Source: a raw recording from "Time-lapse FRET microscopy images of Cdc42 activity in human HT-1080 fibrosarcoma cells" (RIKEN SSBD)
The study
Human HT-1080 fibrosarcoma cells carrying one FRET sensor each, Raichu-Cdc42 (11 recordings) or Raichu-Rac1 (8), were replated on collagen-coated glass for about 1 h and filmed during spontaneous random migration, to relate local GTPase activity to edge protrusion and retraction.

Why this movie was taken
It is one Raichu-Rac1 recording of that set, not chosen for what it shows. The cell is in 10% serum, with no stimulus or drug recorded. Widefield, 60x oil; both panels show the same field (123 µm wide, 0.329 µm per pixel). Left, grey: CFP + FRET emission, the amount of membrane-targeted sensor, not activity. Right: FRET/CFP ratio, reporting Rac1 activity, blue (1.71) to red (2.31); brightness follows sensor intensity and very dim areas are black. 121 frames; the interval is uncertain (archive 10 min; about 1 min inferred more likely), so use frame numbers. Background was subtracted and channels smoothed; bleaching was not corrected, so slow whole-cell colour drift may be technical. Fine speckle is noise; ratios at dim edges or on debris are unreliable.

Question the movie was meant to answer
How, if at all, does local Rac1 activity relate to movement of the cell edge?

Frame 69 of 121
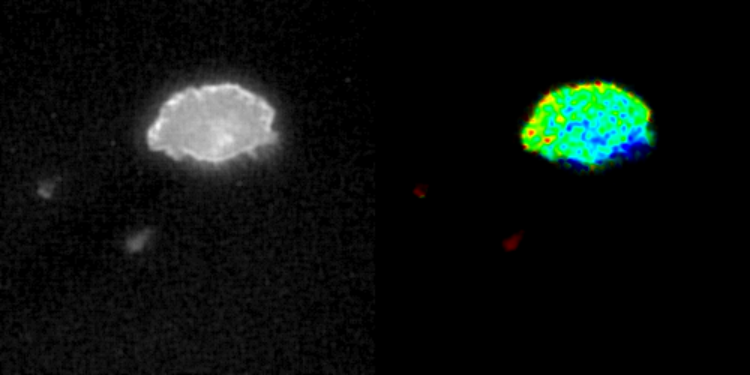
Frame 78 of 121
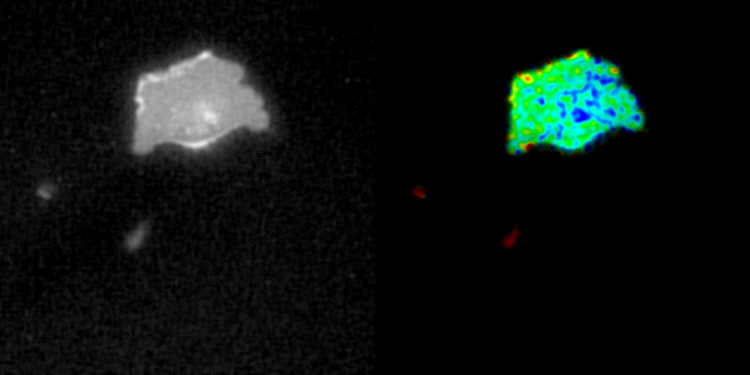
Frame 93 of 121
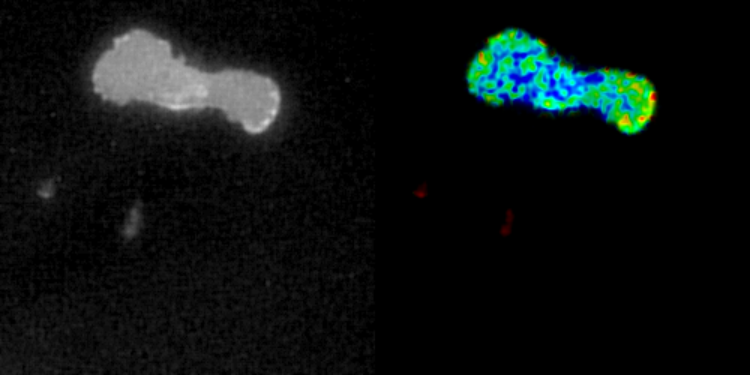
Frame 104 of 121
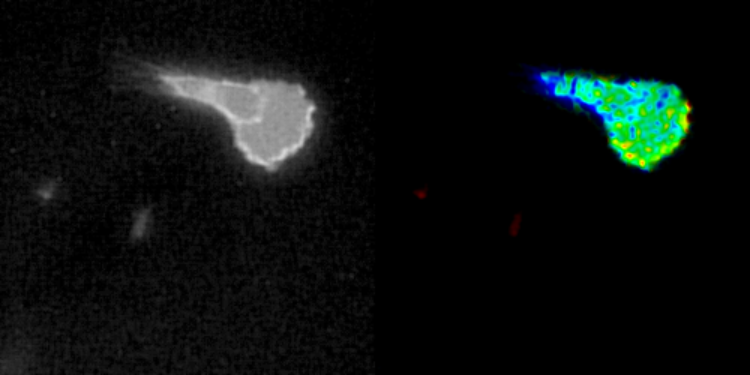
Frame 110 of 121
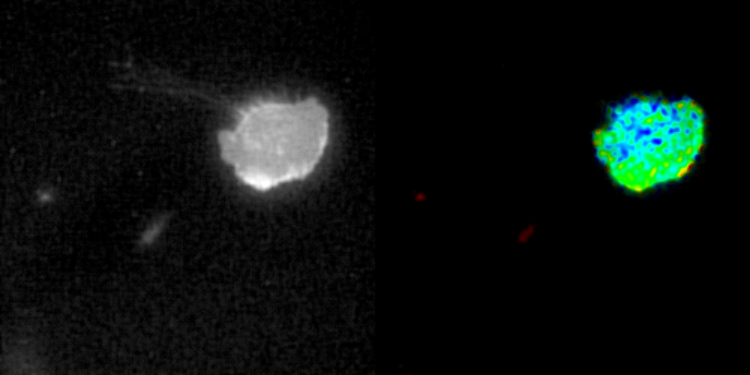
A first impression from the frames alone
The smaller, newer lobe wins the two-front contest, and the Rac1 balance tips before the loser recoils. Seen: at frames 90-93 the older lobe is larger and continuous with most of the cell mass, while the newer lobe is small but has the more uniformly raised Rac1 activity. By frames 97-100 the older lobe narrows and reads low. It recoils at 102-104 and the body passes into the newer lobe. Established: fronts in one cell can compete through tension or through shared activators. Inference: relative Rac1 activity, not lobe size or body position, may predict the winner several frames ahead. Sensor in the losing lobe is bright enough to make this comparison more reliable than those at dim tips. It is a single event.

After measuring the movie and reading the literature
Losing cell front dims as it stalls
In five two-front episodes from four crawling tumour cells, the losing front's Rac1 activity fell around the time it stopped growing and before its fastest pull-back, so Rac1 marked the losing side but was not shown to choose or forecast it.

The tests that would show cause, or Rac1 choosing the winner, cannot be run on these movies: no perturbation, RhoA, adhesion or Cdc42 movie was available, and the events were selected by eye. The test that could be run, whether the winner's Rac1 is higher before the loser stalls, did not support prediction.

In the main movie the contest is real. At frame 90 the left lobe with the body covers 973 µm2 and the newer right lobe 166; by 102 they are 410 and 685, and the left recoils at 103. The right lobe's Rac1 lead is not present through frames 90-93 as described. Comparing equal caps 2-6 µm from the edge, so that the low-ratio body is not counted against the larger lobe, the fronts differ by +0.005, SD 0.035, over frames 84-92. At 93 the difference steps to +0.127 and persists. That is when the left lobe stops growing: +16, +2, -3 µm2 at 92, 93, 94. So the balance tips ten frames before recoil, but not before the stall.

Four more switching events in three other Rac1 cells were measured. In 5 of 5 events from four cells the loser's Rac1 falls before peak recoil, by 1-10 frames across measurement variants. Fall and stall coincide within one frame in 5 of 5 by the default measure, but over 81 variants per event the offset spans -2 to +4 frames, and in the main event the fall more often follows. A fall two or more frames before the stall is rare (0-9% of variants per event).

Several results cut the other way. Cell04 shows a possible 1-3 frame lead. The winner was higher before the stall in both cell02 events, robustly in one; cell03's winner was lower in every variant. Fixed regions in three losing lobes drift down before the stall, which edge advance alone could cause. A cell03 front lost Rac1, then recovered and won. A thin lobe in the main movie lost while its dim tip looked high. Size is no rule: the smaller end won 4 of 6 episodes.

Seen: similar Rac1 at both ends, then loss in the losing lobe around its stall, then recoil. Inferred (about 0.7): Rac1 follows protrusion state. Untested: whether Rac1 loss causes the stall, or tension or adhesion drives both. Frame sampling cannot order changes separated by 30-60 s.

The nearest paper opened, PMC4669460, the probable source, already reports retraction preceding Rac1 inactivation and local protrusion accompanied by retraction elsewhere; PMC5436877 models lamellipodia competing for Rac. What remains is lobe-level timing in five chosen events. Smoothing and averaging could shift the timing by a few frames, but brightness matching, shells and thresholds make a false lobe-wide difference unlikely.

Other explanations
1. Relative Rac1 decides or forecasts the winner while both fronts still advance (first reader). For: cell04 frames 30-33; positive pre-stall difference in the two cell02 events (one robust, one -0.007 to +0.049). Against: straddles zero in main and cell04, negative in cell03 under all variants (-0.069 to -0.016). Probability 0.15.

2. Optical, geometric or processing artefact makes the loser's drop. For: geometry does explain the apparent lead before frame 93; caps narrow as a lobe collapses, so late values are less secure. Against: similar brightness, outer 2 µm excluded, the frame-93 step at three thresholds and two shells, steady whole-cell ratio. Probability 0.05.

3. Smaller or newer lobe wins as a rule. For: the winning end had the smaller cap area at plateau start in 4 of 5 switches. Against: the newer upper lobe loses in cell02 frames 20-40; a sixth episode, cell04 59-78, keeps the larger, higher lobe; so 4 of 6, chosen after seeing outcomes. Probability 0.1.

4. Contractility, tension or adhesion loss drives both stall and Rac1 fall. Compatible with the best explanation and not testable here.

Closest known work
PMC4669460 (opened, passages): nearest, the probable source. Same cell line and sensor; pooled edge analysis finds retraction precedes Rac1 inactivation. What is left here: whole-lobe timing in 5 selected two-front events, no new principle.

PMC5436877 (opened, passages): model of two lamellipodia competing for limited Rac and Rho in melanoma, where one 'wins' or they alternate. Same competition concept; differs: a model constrained by PI3K hot-spot data, not Rac1 FRET timing.

PMC8942371 (opened, passages): Rac1-GTP around protrusion and retraction events with optogenetics; Rac1 rises before protrusion and peaks at maximal retraction speed. Differs: local short cycles; here the losing lobe is low at recoil.

PMC10881163 (opened, passages): Rac1 at leading edges, abrupt fibroblast tail retraction; mainly keratinocyte Cdc42.

PMC4900667 (not opened; abstract): tension limits secondary fronts in neutrophils.

PMC13279283 (not opened; abstract): long-range Rac/Rho coupling through tension.

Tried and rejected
TESTS THE CLAIM NEEDS. Run: edge-matched caps, repetition in other Rac1 cells, lead/lag, and robustness over 3 thresholds x 3 cap lengths x 3 shells x 3 drop criteria ('within one frame' did not survive, so I widened it). Not possible here: Cdc42 comparison, photoactivation or Rac1 inhibition, RhoA or adhesion imaging, blind selection of all bipolar events, absolute frame interval.

Whole-lobe means: rejected, since the waist is undefined before about frame 91 and one half includes the body. Correlation of growth with ratio peaked at lags -1 to +1 in 4 of 5 events but was flat in the main one; frame-to-frame increments gave no consistent order. Registration gave a spurious shift at frames 102-105; debris centroid shows no drift.

PROCESSING. Smoothing, the 10 µm cap average and colour-coded display could hide a brief signal in the outer 2 µm and clip extreme ratios (clipped-blue below 3% in sampled frames). They can shift the apparent fall by a few frames; they are unlikely to create the lobe-wide difference of 0.1-0.2.

A dim thin lobe in the main movie, frames 7-17, kept a reddish tip while losing (by eye; dim and not measured), which speaks against a general rule.

